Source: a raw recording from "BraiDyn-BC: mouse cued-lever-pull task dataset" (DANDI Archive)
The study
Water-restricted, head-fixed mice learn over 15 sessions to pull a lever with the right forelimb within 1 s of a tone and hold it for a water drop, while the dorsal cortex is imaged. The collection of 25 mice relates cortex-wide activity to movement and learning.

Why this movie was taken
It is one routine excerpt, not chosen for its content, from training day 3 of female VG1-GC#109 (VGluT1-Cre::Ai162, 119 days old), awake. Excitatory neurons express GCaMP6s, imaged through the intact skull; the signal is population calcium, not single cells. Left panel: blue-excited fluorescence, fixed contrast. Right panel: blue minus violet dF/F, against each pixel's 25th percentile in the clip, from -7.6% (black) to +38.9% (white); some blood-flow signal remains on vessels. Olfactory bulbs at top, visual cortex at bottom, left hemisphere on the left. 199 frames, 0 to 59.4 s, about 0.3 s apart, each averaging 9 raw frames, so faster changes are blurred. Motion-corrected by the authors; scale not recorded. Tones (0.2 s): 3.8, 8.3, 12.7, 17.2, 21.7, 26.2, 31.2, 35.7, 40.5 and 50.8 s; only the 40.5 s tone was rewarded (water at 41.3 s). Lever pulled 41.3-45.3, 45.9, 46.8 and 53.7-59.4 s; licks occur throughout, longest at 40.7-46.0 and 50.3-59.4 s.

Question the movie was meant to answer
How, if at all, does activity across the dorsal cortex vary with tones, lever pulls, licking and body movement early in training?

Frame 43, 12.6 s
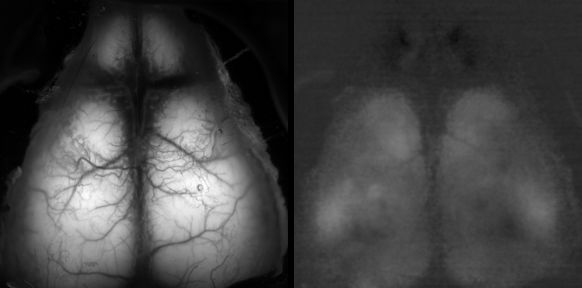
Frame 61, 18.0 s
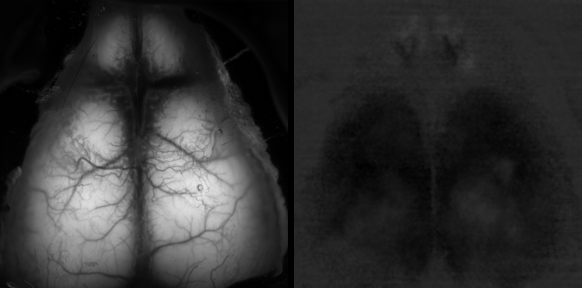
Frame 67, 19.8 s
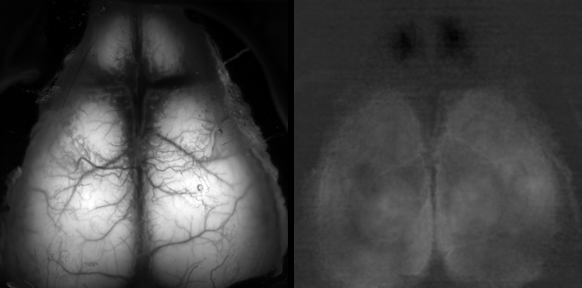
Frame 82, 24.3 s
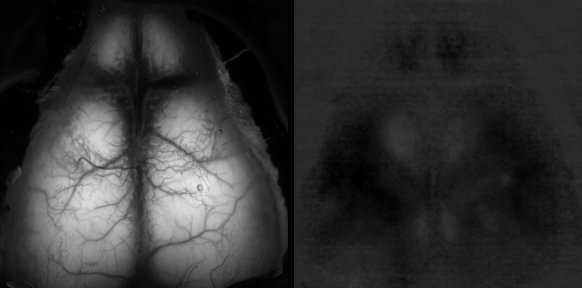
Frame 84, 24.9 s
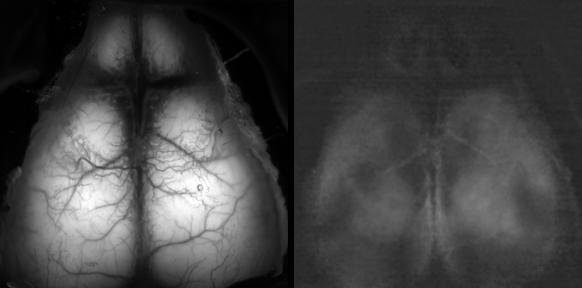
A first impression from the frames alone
One-hemisphere frontal-barrel coactivation that changes side in a nearly still animal. Seen: left medial frontal and left barrel patches are active together at 27.9 s while the right hemisphere is deeply silent. The notes record the right-sided pair at 34.5 s and 57.3-57.6 s, and barrel patches taking turns at 10.5-12.3 s, with left-right imbalances correlated at about 0.8. Known: motor and barrel cortex are reciprocally connected within a hemisphere, while callosal links usually keep widefield activity symmetric. Inference: one-sided whisking or contact could drive the pair, or a local loop could ignite without movement. The loss of bilateral symmetry is the unusual part.

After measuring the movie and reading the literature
One-sided whisker-cortex events include frontal cortex, switch sides
In one minute of recording from a head-fixed mouse, 12 of 13 moments when the whisker-touch area was lopsided between hemispheres had a clear same-side lopsidedness in a frontal, probably whisker-motor, area, with the favoured side switching; what caused each moment is not known.

What cannot be settled comes first. Left and right whiskers were not scored in the material available, so the trigger is unknown, and the pattern failed in one of four awake mice (rec_16130937: r 0.03, 2 of 9 events).

The observation itself is real. At 27.9 s the left barrel and left medial frontal patches stand out while the right hemisphere is dark; at 34.5 s the right pair does the same. Left-minus-right imbalances of the two areas correlate at 0.79 with zero lag, and no circular shift exceeds 0.20. In 12 of 13 events the frontal imbalance exceeds one SD on the barrel's side, against 14% by chance; after removing the imbalance of the rest of the hemisphere r is still 0.82. Whisker-pad stimulation in the same animal confirms the barrel site. The frontal site as whisker motor cortex is inferred.

Several measurements narrow the claim. At 10.5 s the barrel is one-sided with little frontal imbalance. The 57.3 s event is left-sided, not right, and the animal is then pulling and licking. The two sides still correlate at 0.91-0.92, and the antisymmetric part is about 3% of variance. Blue light alone gives weaker coupling (0.42; 0.67 high-passed).

It repeats in three of four other awake movies, with partial r of 0.52-0.55; one of these is sensitive to where the mirror line is drawn. Under anaesthesia all four unstimulated barrel events are one-sided but only two carry the frontal area. Barrel asymmetry therefore does not require voluntary whisking; whether the pair does is open.

Could the processing have made it? Smoothing of 1 px cannot join patches some 90 px apart; nine-frame averaging hides lags but does not create side matching; the per-pixel baseline is fixed, so it cannot make switching sides; black clipping only truncates troughs. Light from deeper or lateral tissue is projected onto the surface, so areal identity is approximate. The clip is one minute of thirty, so frequency in the session is unknown.

The simplest account is that whatever favours one barrel cortex is shared with its linked frontal area in that hemisphere. The nearest paper opened, PMC5438099, already shows barrel-motor synchrony within a hemisphere; PMC6510533 splits ongoing activity into bilateral and unilateral parts; PMC8253780 shows weaker coupling of the two barrel cortices during whisking. The source paper does not mention the pairing in the passages read. What is left is the side-switching coupled imbalance, a short step from known connectivity. Decisive test: score both whisker pads and ask whether pairs survive whisk-free periods.

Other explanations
1) One-sided whisking or whisker contact triggers at least some awake events: about 55%, compatible with the network explanation. For: barrel site, separate small spots at 57.6 s, known asymmetric whisker positioning in head-fixed mice (PMC9426778), and the weaker frontal arm under anaesthesia (slope 0.21 vs 0.47). Against as sole cause of barrel asymmetry: unstimulated barrel asymmetry under anaesthesia. Not testable: no whisker record here; face camera sees the right side only.
2) Local or thalamic spontaneous fluctuation without movement triggers some: about 40%. For: two anaesthetised pairs, low load at 27.9 s. Against: two of four unstimulated anaesthetised events lack the frontal partner; load sensor does not see whiskers.
3) Blood flow or brain shift: under 5%. Against: 0.14 px range; barrel imbalance same size in blue alone; violet barrel-frontal r -0.28 raw, 0.09 high-passed. For: frontal violet drift is large and blue-only coupling weaker.
4) Whole-hemisphere gain imbalance: under 5% in the main movie (partial r 0.82). In the others it explains part: r drops to 0.38-0.55.
5) Projection, averaging or excerpting: see full report; under 5% for the main pattern.

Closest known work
NEAREST: PMC5438099 (opened, passages): spontaneous mouse GCaMP6 seed maps show intrahemispheric synchrony between barrel and motor cortex, r about 0.7 after global signal removal. Same pairing; differs: no left-minus-right signal or side switching in the passages read. It credits earlier work; its references include Vanni & Murphy 2014 and Mohajerani 2013 (both tried, not in open collection).
PMC6510533 (opened, passages): widefield; separates (left+right)/2 and (left-right)/2 ongoing activity, bilateral dominates, correlation falls with distance from midline, M2 less bilateral during task. Same decomposition; no barrel-frontal coupling of the asymmetric part in the passages read.
PMC8253780 (opened, passages): both barrel cortices recorded; interhemispheric correlation drops during whisking. No frontal partner.
PMC5328594 (opened, passages): single barrel neurons link to barrel and motor cortex in both hemispheres.
PMC9426778 (opened, passages): asymmetric whisking in head-fixed mice; no cortical imaging in passages read.
LEFT AS NEW: only the explicit measurement that barrel and frontal left-right differences rise together and switch side from event to event.

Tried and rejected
Rejected as full explanations: brain shift, violet signal, circular-shift surrogates, control regions, whole-hemisphere imbalance and mirror-line placement in the main movie. Came out against or neutral: ipsi vs contra correlations only mildly separable (0.58/0.58 vs 0.29/0.54); antisymmetric PCA did not isolate the pair as a leading component; seed sweep in rec_16130937 did not recover it; two unstimulated anaesthetised events lack a frontal partner. Lag order not resolvable at 0.3 s. Other mice's ROIs were placed by landmark, not whisker mapping.

